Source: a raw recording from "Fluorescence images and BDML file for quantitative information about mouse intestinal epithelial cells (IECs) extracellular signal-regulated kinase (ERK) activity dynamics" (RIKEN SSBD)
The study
The authors imaged ERK activity in mouse small-intestinal epithelium, in a living mouse and in organoids, using the nuclear FRET sensor EKAREV-NLS. Organoids were filmed for a 5-frame baseline, then for 30 frames after adding TPA, EGF or a kinase inhibitor.

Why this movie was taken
It is the baseline before a 1 µM BRAF inhibitor treatment; no drug is added here. It is one of many baselines collected as pre-drug references, many of which lack their treatment run in the archive. The organoid is in Matrigel with EGF/Noggin/R-spondin medium. Two-photon imaging, 840 nm. Left, grey: sensor brightness (CFP+FRET), showing nuclei. Right: FRET/CFP ratio, blue (1.05, lower ERK activity) through cyan, green and yellow to red (1.72, higher), dimmed by brightness; the range is specific to this movie. Top: maximum projection of 26 planes 4 µm apart, ratio from the brightest plane. Bottom: plane 15 alone. 0.497 µm/pixel; 5 frames, 60 s apart, 0 to 4.0 min. Lightly smoothed, drift not corrected; channel order is inferred. Colour outside nuclei does not report ERK.

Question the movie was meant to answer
Without added drug, what is the ERK activity of individual nuclei across the organoid, and does it change over four minutes?

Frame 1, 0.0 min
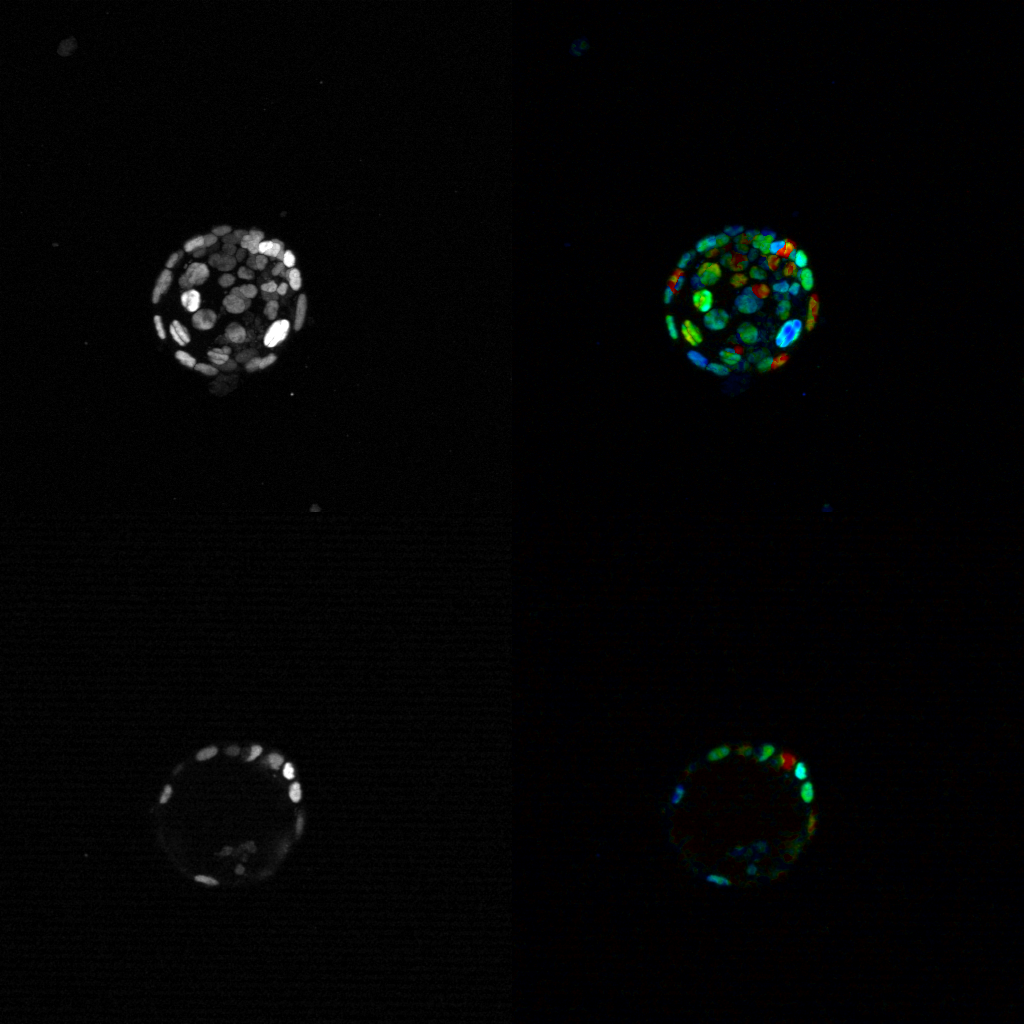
This organoid is a small epithelial cyst about 75 µm across, a single layer of intestinal cells around a fluid-filled lumen. In such cysts the basal side normally faces the Matrigel and the apical side the lumen. EGF in the medium acts through EGFR, RAS, RAF and MEK to activate ERK, which supports proliferation, while R-spondin and Noggin sustain stem and progenitor cells. In each nucleus, ERK phosphorylates EKAREV-NLS and phosphatases reverse this, so the FRET/CFP ratio reports the balance. The later BRAF inhibitor would test how far that balance depends on BRAF; in RAF-wild-type cells elsewhere, such drugs can paradoxically raise ERK through CRAF (PMC4812324).

At this first time point the organoid is a closed sphere with no crypt buds. In the single plane, nuclei form one thin rim, many elongated along the wall, suggesting flattened, perhaps stretched cells. Dim, low-ratio bodies inside the lumen are probably shed cells. ERK activity is mosaic despite the shared medium: high-ratio nuclei sit beside low ones. Sensor abundance does not explain this, since two equally bright, unsaturated nuclei at the lower left read about 1.13 and 1.44. The largest, brightest nucleus is a poorer test: it reads low even at its rim, about 1.20, but its interior is at the top of the display and reads lower still, so detector saturation may contribute. Nuclei split between ratios in the projection may be overlapping cells at different depths. Whether these differences are stable or pulsing cannot be judged yet.

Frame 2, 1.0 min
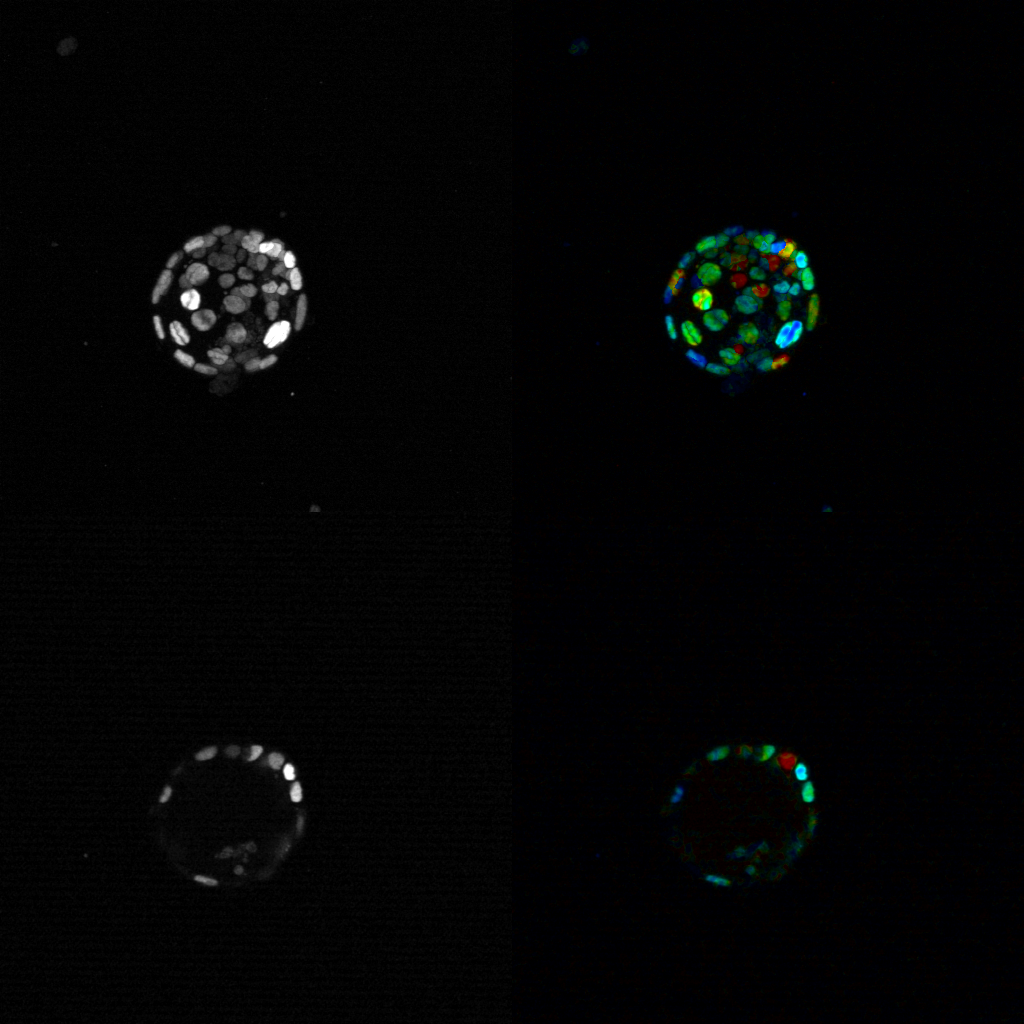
The epithelium keeps its ERK mosaic over this minute: most nuclei hold their rank, the large, bright nucleus stays low, and the ring of nuclei hardly moves. Against that, a few cells drift in opposite directions. A small nucleus in the upper middle of the cyst goes from intermediate to high ratio, while the elongated nucleus on the right flank falls from high to intermediate, a drop also seen in the single plane. Opposite changes argue against a shared cause such as a shift in the medium or laser power, and fit kinase and phosphatase balance being set cell by cell.

One minute is short but plausible for the sensor to begin following a changing balance; one interval cannot separate that from noise in dim nuclei. At the upper right, a nucleus eases down in the projection while the nucleus at the same place in the single plane stays high. The projected one is much brighter, so the two views probably report different cells stacked in depth, and the dip in one says nothing about ERK in the other.

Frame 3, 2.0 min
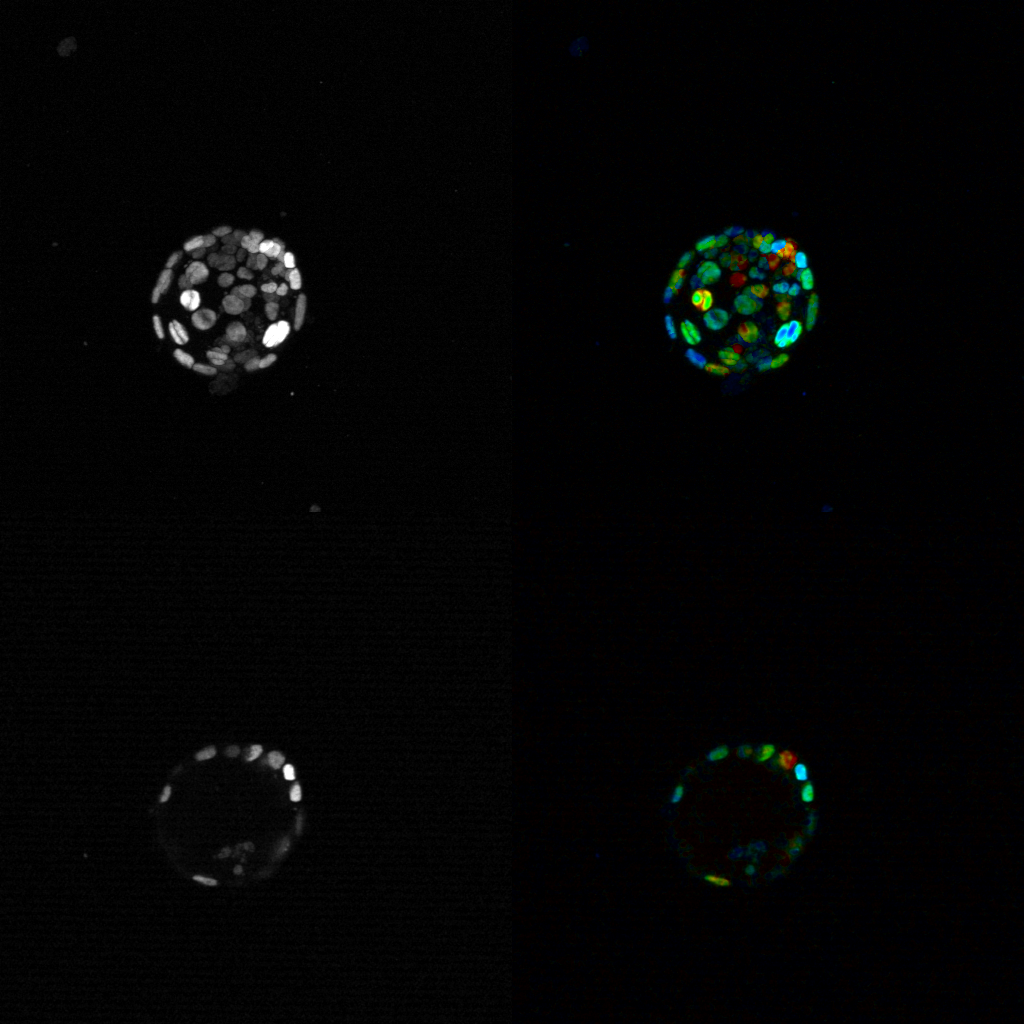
Individual cells keep shifting their ERK balance while the epithelium as a whole holds its mosaic. The clearest rise is in a flattened cell at the bottom of the wall, whose nucleus goes from about 1.2 to 1.5 throughout its length in the single plane, so overlapping depths cannot explain it. The projection shows the same jump, but probably from the same plane, so it is not a second measurement. Its low-ratio neighbour does not follow, giving no sign of ERK activation spreading between them. Slower climbs now span two intervals in the face-on nucleus just right of the centre, from about 1.3 to 1.5, and in another toward the bottom.

Other cells go down. At the lower right, a wall nucleus falls from high to intermediate, the right-flank nucleus drops further, so its decline now spans two intervals, and a high nucleus touching the central one eases. Such falls probably mean phosphatases are outpacing ERK locally. Changes that continue in one direction are harder to blame on noise, and a small axial shift should not matter much in the projection.

The high-ratio upper-right nucleus in the single plane eases only slightly.

One caution: the two brightest nuclei read lowest in their brightest interiors, so detector saturation may depress their ratios.

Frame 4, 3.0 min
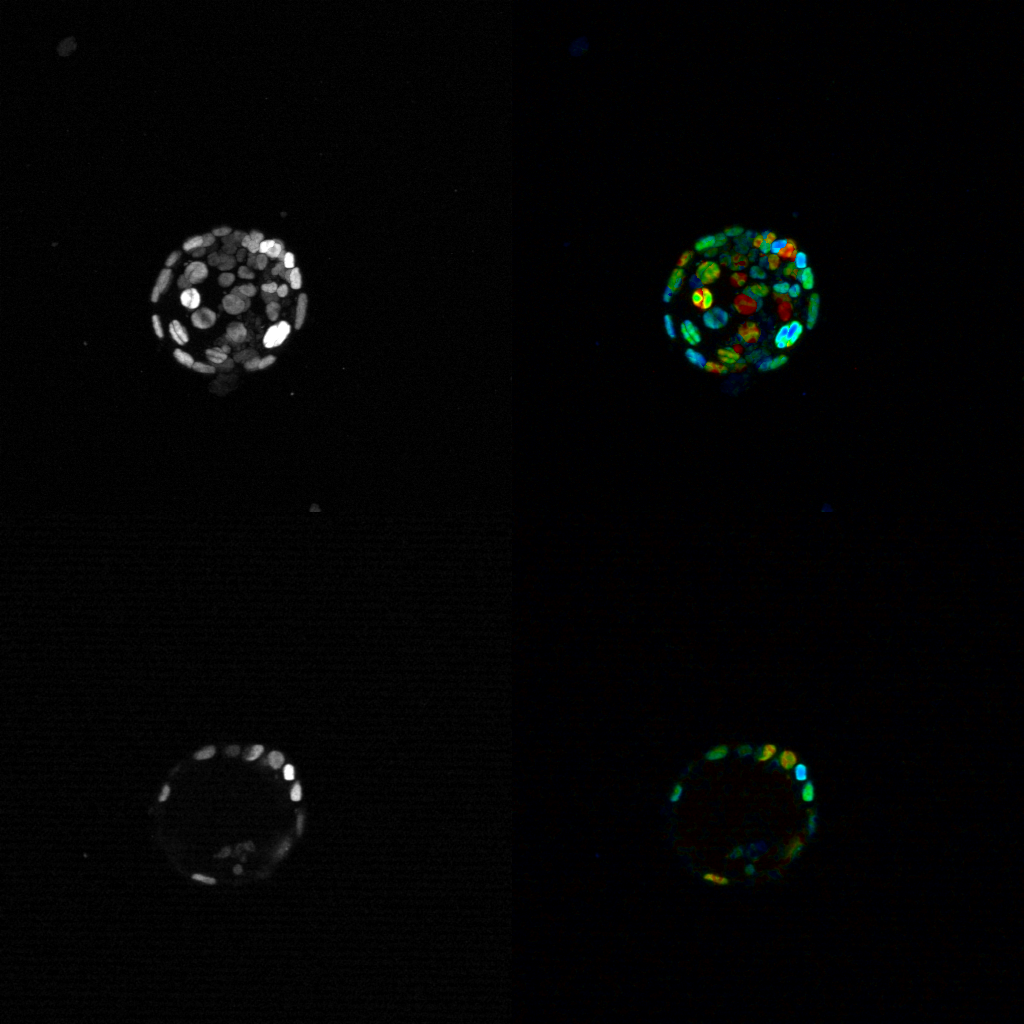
Rises in ERK activity outnumber falls about three to one this minute, although falls continue elsewhere and the mean ratio across nuclei moves up only about 0.04. The largest jump is in a face-on nucleus at the cyst's centre, from low-intermediate to high after a slight climb. The nucleus to its right also turns high, its third rise in a row, and nuclei toward the upper left begin to rise, yet a low-ratio neighbour left of centre does not follow. These could be the onsets of cell-autonomous ERK pulses; stochastic ERK activation is known in MDCK cysts (PMC6387119). The central nucleus is absent from the single plane, so a switch in sampled depth must be considered. That is unlikely: its outline and brightness hardly change, almost the whole nucleus turns high together, and the line across it marks only a slightly lower ratio, with no low-ratio half as expected if two cells were stacked there.

The single plane gives independent evidence. At the upper right, the long-high nucleus eases down while its neighbour rises, so adjacent cells still shift in opposite directions. The bottom-wall nucleus climbs a little further, making its rise more credible. The lower-right wall nucleus continues down in the projection, while the right-flank nucleus levels off.

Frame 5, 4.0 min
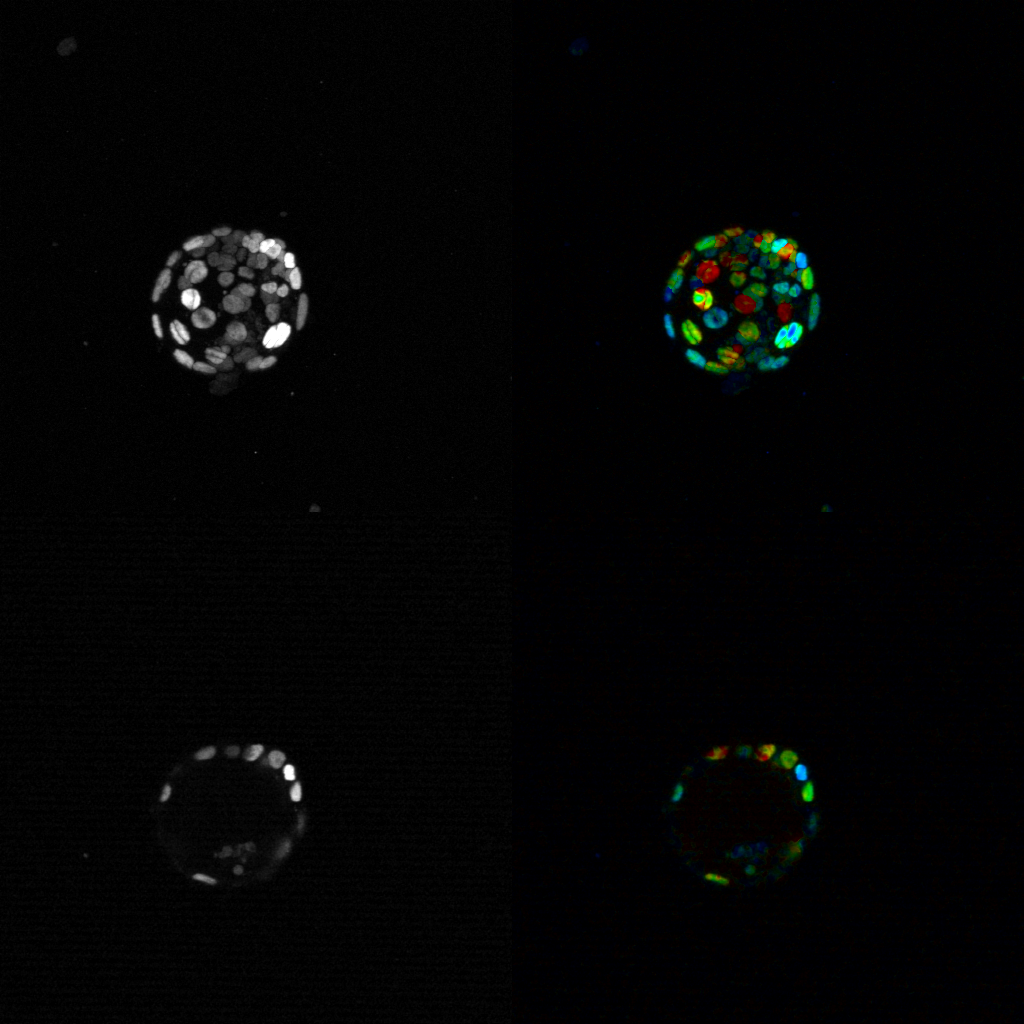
ERK activity rises together in a patch of the upper-left wall and cap, while cells elsewhere keep moving in both directions. The large upper-left nucleus completes a two-step rise from intermediate to high with little change in brightness or shape, which fits a real onset of ERK activation. Several nuclei near it also turn high, including one at the top of the rim and a wall nucleus that jumps in the single plane. The grouping is tighter than chance placement of such changes would give, so local coupling is possible. Others in the same sector stay low or fall, and one interval cannot show whether activity spread. The central nucleus and the one to its right stay high, while the low neighbour left of centre remains low.

Other cells reverse. The small upper-middle nucleus that rose early falls to intermediate, and the bottom-wall nucleus drops back only partly, still well above its starting ratio. In the single plane, the upper-right nucleus declines further. These reversals may include pulses being ended by phosphatases and feedback. ERK pulses in mouse embryonic stem cells most often last about 6 min (PMC8918804), so few could run their full course here.

Over four minutes, then, the mosaic endures but its members change places: a cell's first ratio only weakly predicts its last. About as many nuclei end clearly higher as lower, with a slight upward lean, so any BRAF-inhibitor effect must be judged across many cells.

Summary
EGF and other inputs can drive ERK through RAF and MEK. In each nucleus ERK phosphorylates EKAREV-NLS while phosphatases reverse it, so the FRET/CFP ratio tracks that balance. Here a closed, bud-free epithelial cyst kept its shape and nuclear arrangement for four minutes while individual cells apparently changed ERK activity.

At 0 min, high- and low-ratio nuclei were already neighbours. By 1–2 min the right-flank nucleus had fallen and a bottom-wall nucleus had risen. At 3 min the central nucleus and one to its right, which had been climbing since 1 min, became high, and both stayed so at 4 min. By then a large upper-left nucleus and several near it had also become high. In the single plane, an upper-right nucleus stayed high through 2 min, then fell to intermediate by 4 min as its neighbour rose. The bottom-wall nucleus fell back partly by 4 min, remaining well above its starting ratio.

Most changes look independent, probably reflecting cell-specific input and feedback. The grouped upper-left rise at 4 min hints at local coupling, but no travelling wave was shown.

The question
The movie answers partly. Without added drug, ERK activity differs widely between nuclei in every frame, and many nuclei change: 22 of 45 end clearly higher and 16 lower, with the mean ratio up only about 0.04, no clear tissue-wide trend. The spread persists but the ranking does not; first and last ratios correlate weakly (0.15 to 0.35 depending on how nuclei are outlined). In three companion baselines the projected ranking held better (0.67 to 0.83), so this cyst is unusually changeable. Differences between time points grow with the interval, and many nuclei move in one direction for several frames, unlike frame-by-frame noise.

The best single-plane evidence is the upper-right pair, which shifts in opposite directions at 3–4 min, and the bottom-wall nucleus. The central nucleus's jump appears only in the projection, but its unchanged outline and brightness make a change of sampled depth unlikely.

Five frames cannot establish pulse frequency or duration: in mouse embryonic stem cells pulses most often last about 6 min (PMC8918804), longer than this movie. Saturation limits the brightest nuclei and noise the dimmest. Nothing here shows how much of the activity depends on BRAF.

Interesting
1. Nuclei are smaller and more crowded toward the upper right than elsewhere, in every frame; several there have less than half the projected area of the large nuclei at the lower left. This could be a proliferative or future crypt region, though uneven sensor expression and stacking in depth could mimic it. Confidence is low to moderate. A membrane stain, Lgr5 and lysozyme markers, EdU and several days of imaging would test it.

2. Several large nuclei carry a persistent dark groove, for example at the lower left. It could be a fold in the nuclear envelope, perhaps related to flattening, or a sensor-poor nucleolus, or two overlapping nuclei. The groove is fairly certain; its cause is not. Lamin and nucleolar staining at high resolution, before and after the lumen is deflated, would separate these.

3. Small bodies differ sharply in ratio. The dim ones in the lumen, probably shed cells, read mostly low but fluctuate, and one climbs from about 1.2 to 1.3, within the range of wall nuclei, so loss of ERK activity is not shown. By contrast, one small round body near the bottom of the projection, about 4 µm wide, stays at the top of the range in every frame. It could be a small nucleus with sustained ERK activity or a nuclear fragment with an unreliable ratio. Live caspase and membrane-integrity dyes, longer imaging and a non-phosphorylatable sensor would test both.

